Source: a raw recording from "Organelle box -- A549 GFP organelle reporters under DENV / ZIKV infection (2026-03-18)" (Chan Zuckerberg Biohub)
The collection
Live A549 human lung adenocarcinoma cells, each well carrying one GFP-tagged organelle marker, were imaged in 3D every 6 h on a spinning-disk confocal in two uninfected wells, one dengue-virus well and one Zika-virus well. With the MAP4 marker there are 9 dengue fields (C1), 9 Zika fields (D1) and 18 uninfected fields (A1, B1). Nobody chose this field for what it shows.
This movie: one field of dengue well C1. Left, GFP-tagged MAP4, a marker for microtubules, as a maximum projection that may not span the cells' whole depth, shown with gamma 0.7 and fixed contrast; the brightest parts can saturate. Right, label-free phase reconstructed from brightfield, one plane. 0.353 µm per pixel. Four frames, at 0, 6, 12 and 18 h after the first; filming began a few hours after virus was added, and the dose is not given. No channel reports which cells are infected. Cells can move, divide or detach unseen between frames. Bleaching, drift and focus are not corrected. Fields of one well may overlap and are not independent replicates.

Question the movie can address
What happens, if anything, to cell number, cell shape and the MAP4 pattern over 18 h in a dengue-exposed well, and does it differ from uninfected wells?

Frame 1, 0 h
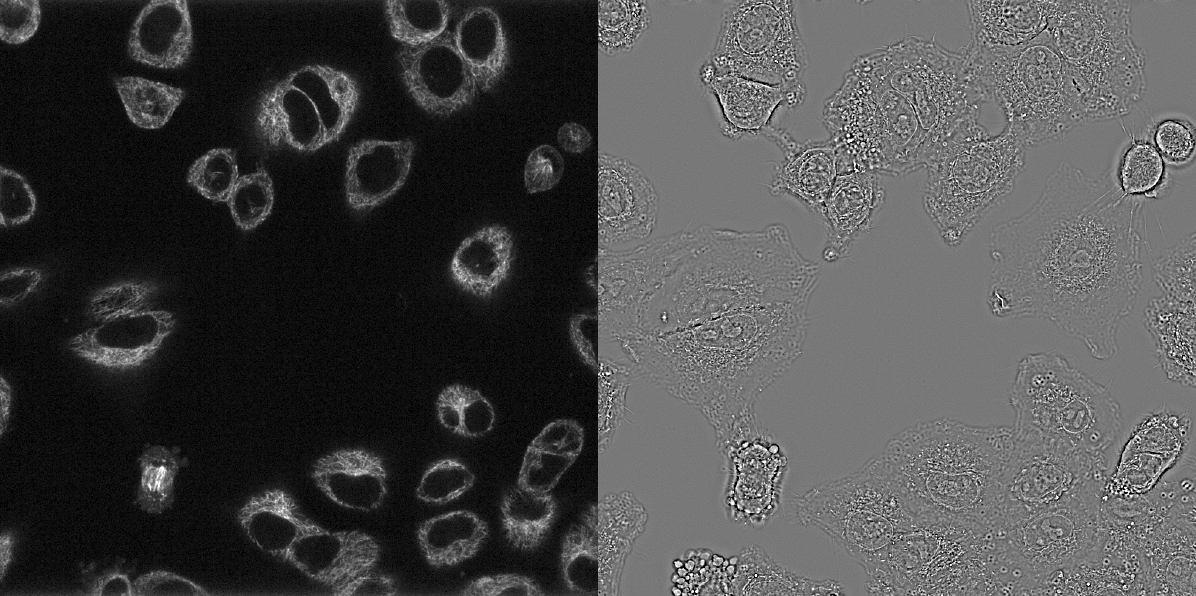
These A549 lung carcinoma cells carry GFP on MAP4, a protein that binds along microtubules and stabilises them, so the signal traces the tracks that position the ER and Golgi, carry vesicles and build the spindle. Dengue virus replicates on remodelled ER membranes around the nucleus. In other work, the related Zika virus gathers microtubules within about 20 h into a cage around its replication sites, a finding resting on one study [PMC11891074], so a similar rearrangement, fewer divisions or cell loss are the changes to look for here.

A few hours after virus addition, most cells look like ordinary interphase cells. MAP4 filaments form a dense mesh around the nucleus, which excludes the marker, while phase shows lamellae spreading far beyond the bright mesh; microtubules there are probably too sparse or outside the projected depth. The cells form loose islands with open space to grow into. One is dividing: bright parallel bundles lie between two dark gaps, probably the separating chromosomes, and its ends bleb, which fits anaphase. At least this cell can still build a working spindle. Two neighbouring rounded cells may be recent daughters or poorly attached; the larger holds a fan of microtubules and retraction fibres. One heavily blebbed cell at the lower edge still has a MAP4 ring around a nucleus, so it may be blebbing as it respreads rather than dying. Uninfected cells also show blebbed rims and rounded shapes, so none of this identifies infection.

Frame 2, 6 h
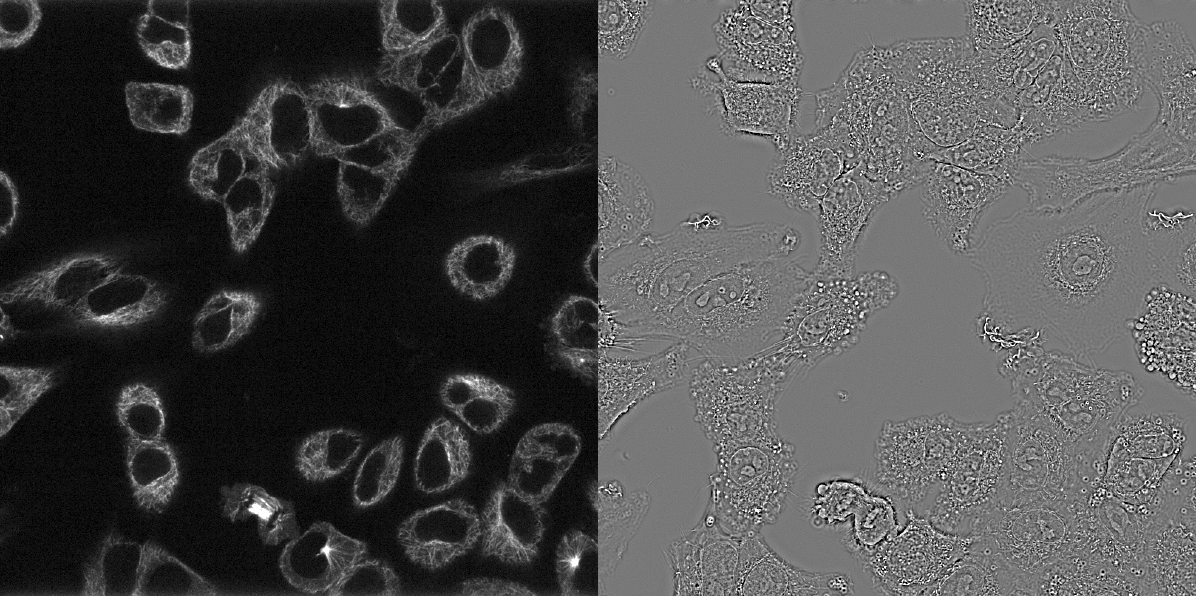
The culture is still growing: the cell seen in anaphase at 0 h has probably completed division, because two neighbouring cells of similar size now sit in its place, each with an interphase MAP4 mesh around one nucleus. A different cell nearby is in late anaphase or telophase, with bright midzone bundles, dark chromosome-like gaps either side and two lobes pinching apart in phase. Mitosis therefore still runs in at least some cells, whether or not they are infected.

Several interphase cells now show a bright focus with radiating microtubules, probably a centrosome, perhaps maturing before division or simply lying within the projection. The two rounded cells are gone and an elongated, spread cell lies there; flattening or replacement would both fit. At the lower edge, a spread cell with a smooth margin, an intact nucleus and a MAP4 mesh occupies the blebbed cell's place beside the same neighbour. That cell has probably stopped blebbing and flattened, although replacement by a neighbour is possible; no remains show that it died. One widely spread cell has a tighter perinuclear MAP4 ring, but most meshes were already perinuclear, so this is not evidence of a viral cage.

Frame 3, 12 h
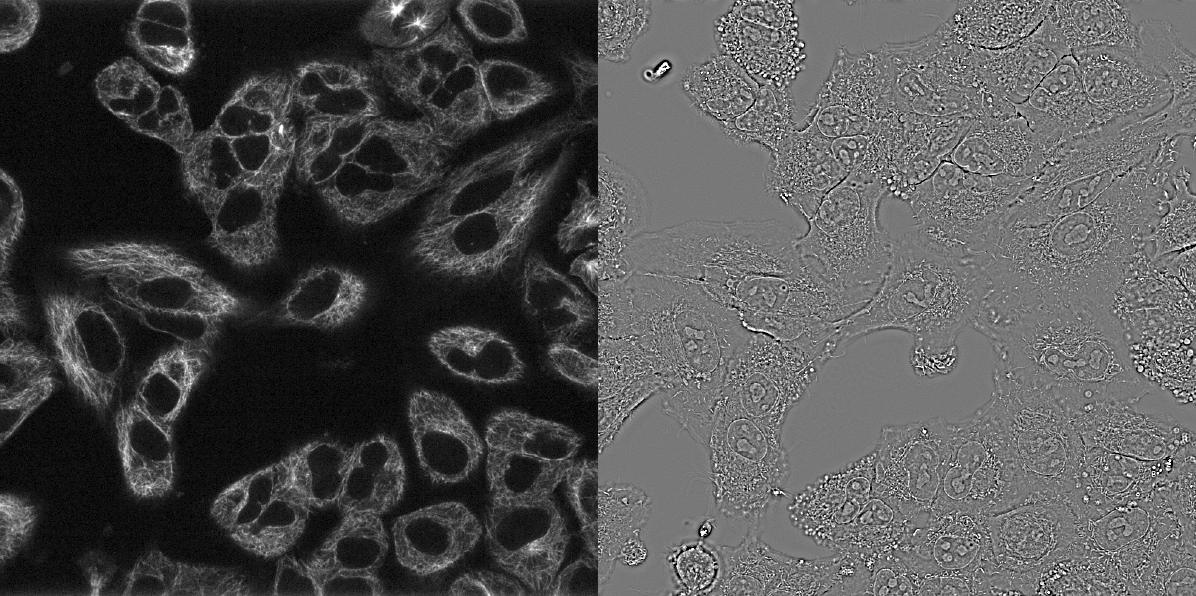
The population keeps growing and spreading. More nuclei are in view and the islands have joined, though migration into the field may add to division. The cell seen in late division at 6 h has probably finished, since two adjacent nuclear spaces in interphase MAP4 mesh now lie close to its position, attached to the neighbouring island. In the upper island, another cell has two bright asters, which fits centrosomes separating into spindle poles in early mitosis. Division therefore still continues in this exposed well.

Several spread cells now show long, parallel microtubule arrays along their flanks. The share of the field with clear MAP4 signal rises from about 21% to 37%, far more than the ground the cells cover in phase, so more of each cell's network has become visible. Spreading and flattening or a change in projected depth would do this. The same interval brings a similar rise in uninfected fields, so it is not a dengue effect. The cell with the tight perinuclear ring is probably the round-nucleus cell now beside an elongated neighbour. Its filaments reach far outward, weakening any case for a lasting cage. One rounded, blebbing cell cut off by the lower edge holds a bright MAP4 focus on a dim background; it could be in mitosis, newly divided or detaching.

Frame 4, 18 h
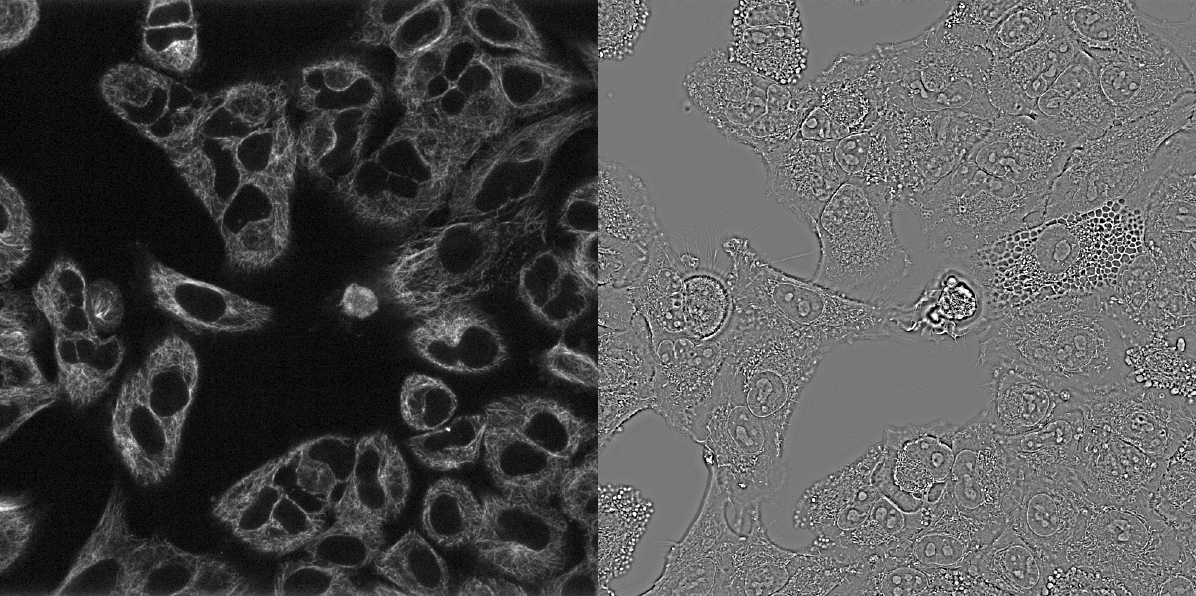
One cell has probably died and another has filled with vacuoles, while division continues around them. A shrunken, rough body with compact MAP4 signal, no resolvable filaments and trailing membrane shreds now lies in the central gap, which fits a cell whose cytoskeleton has collapsed. It is probably the lone cell that stood there at 12 h, although that cell may instead have moved to the neighbouring island. The ruffled membrane tuft on that cell at 12 h was no sign of dying: uninfected cells carry the same tufts.

Beside this body, phase shows vacuoles packing the cytoplasm like foam around an intact nucleus. This is probably the round-nucleus cell followed earlier. Its MAP4 filaments survive but look looser and looped, as if vacuoles push them apart, which is unlike a cage. Zika virus can fill cells with ER-derived vacuoles before a paraptosis-like death [PMC6971992], but swollen endosomes or other stress would fit too. No such foamy cell was seen in three uninfected fields, nor in two other dengue fields, so it is a rare event of unknown cause.

Two small cells share a bright dot, probably a midbody, where one larger cell sat. A rounded cell in the left island holds a fan of microtubules; another indents a neighbour in the lower island. Either could be engulfed or rounding. Most interphase meshes persist. Without infection labels, these isolated changes cannot be assigned to dengue.

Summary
Microtubules organise the interior of these A549 cells and are rebuilt into a spindle at division; GFP-MAP4 reports both states. At 0 h, loose islands of cells carried perinuclear interphase meshes, and one cell was probably in anaphase. By 6 h, two interphase cells sat in its place and another cell was in late division. At 12 h, a third cell carried two bright asters, and many spread cells had long parallel arrays. At 18 h, a probable midbody joined two small cells. Nuclei rose from roughly 37 to 57 by eye and the islands merged, through division, probably with some migration into the field.

Damage stayed local and late. A blebbed cell at 0 h probably flattened, since a spread cell with a MAP4 mesh occupied its place at 6 h. At 18 h, one cell had collapsed into a compact MAP4-bearing body, and another had filled with vacuoles. The collapsed body was probably the lone central cell of 12 h, although that cell could instead have moved to the left island and the body come from another cell.

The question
Cell number rose from 0 to 18 h, so death did not outpace division and arrival. Cells spread and joined, and MAP4 meshes persisted in most of them. The tight ring at 6 h did not develop into a lasting cage: the probable same cell had far-reaching filaments at 12 h and loose ones around vacuoles at 18 h.

Compared with three uninfected fields from two wells, the main course looks the same. The area with clear MAP4 signal grew 2.2-fold here, 2.1- to 2.7-fold in those fields and 2.2- to 2.3-fold in two other fields of this dengue well, with long arrays appearing by 12 h in both conditions. Divisions, rounded cells, blebbed rims and membrane tufts also occur without virus. Only the foamy cell was absent from all five other fields; a shrunken MAP4-bearing body like the one here also appeared in one other dengue field and was not seen in the three uninfected ones. These counts are far too small to show a dengue effect. The movie cannot separate infected from uninfected cells, and 18 h may be too early for widespread dengue damage.

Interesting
1. One cell filled with vacuoles between 12 and 18 h while keeping its nucleus and filaments. This could be ER swelling, as described for Zika virus [PMC6971992], with or without infection, or endosomal swelling. The vacuoles are clear; their origin is unknown. ER and endosome markers, with staining for viral envelope or NS3, would separate these.

2. At 18 h, round cells sit within or against neighbours in the left and lower islands, and they still contain MAP4. They could be cell-in-cell structures, engulfed dying cells or cells rounding for mitosis. Rounded cells also sit within an uninfected island, so infection is not required. I have low confidence in any one; membrane labelling, z-stacks and a DNA stain would decide.

3. Several cells show nuclear spaces divided by MAP4 strands. In an upper-left cell, probably the same one, a strand persists from 6 to 18 h. It could mark a deeply cleft nucleus, two closely apposed daughters, two nuclei after failed cytokinesis, or overlapping cells. Uninfected fields show such strands too, so they probably belong to this cell line or its tagging rather than to dengue. Nuclear and membrane labels imaged every few minutes, in tagged and untagged uninfected cells, would test this.

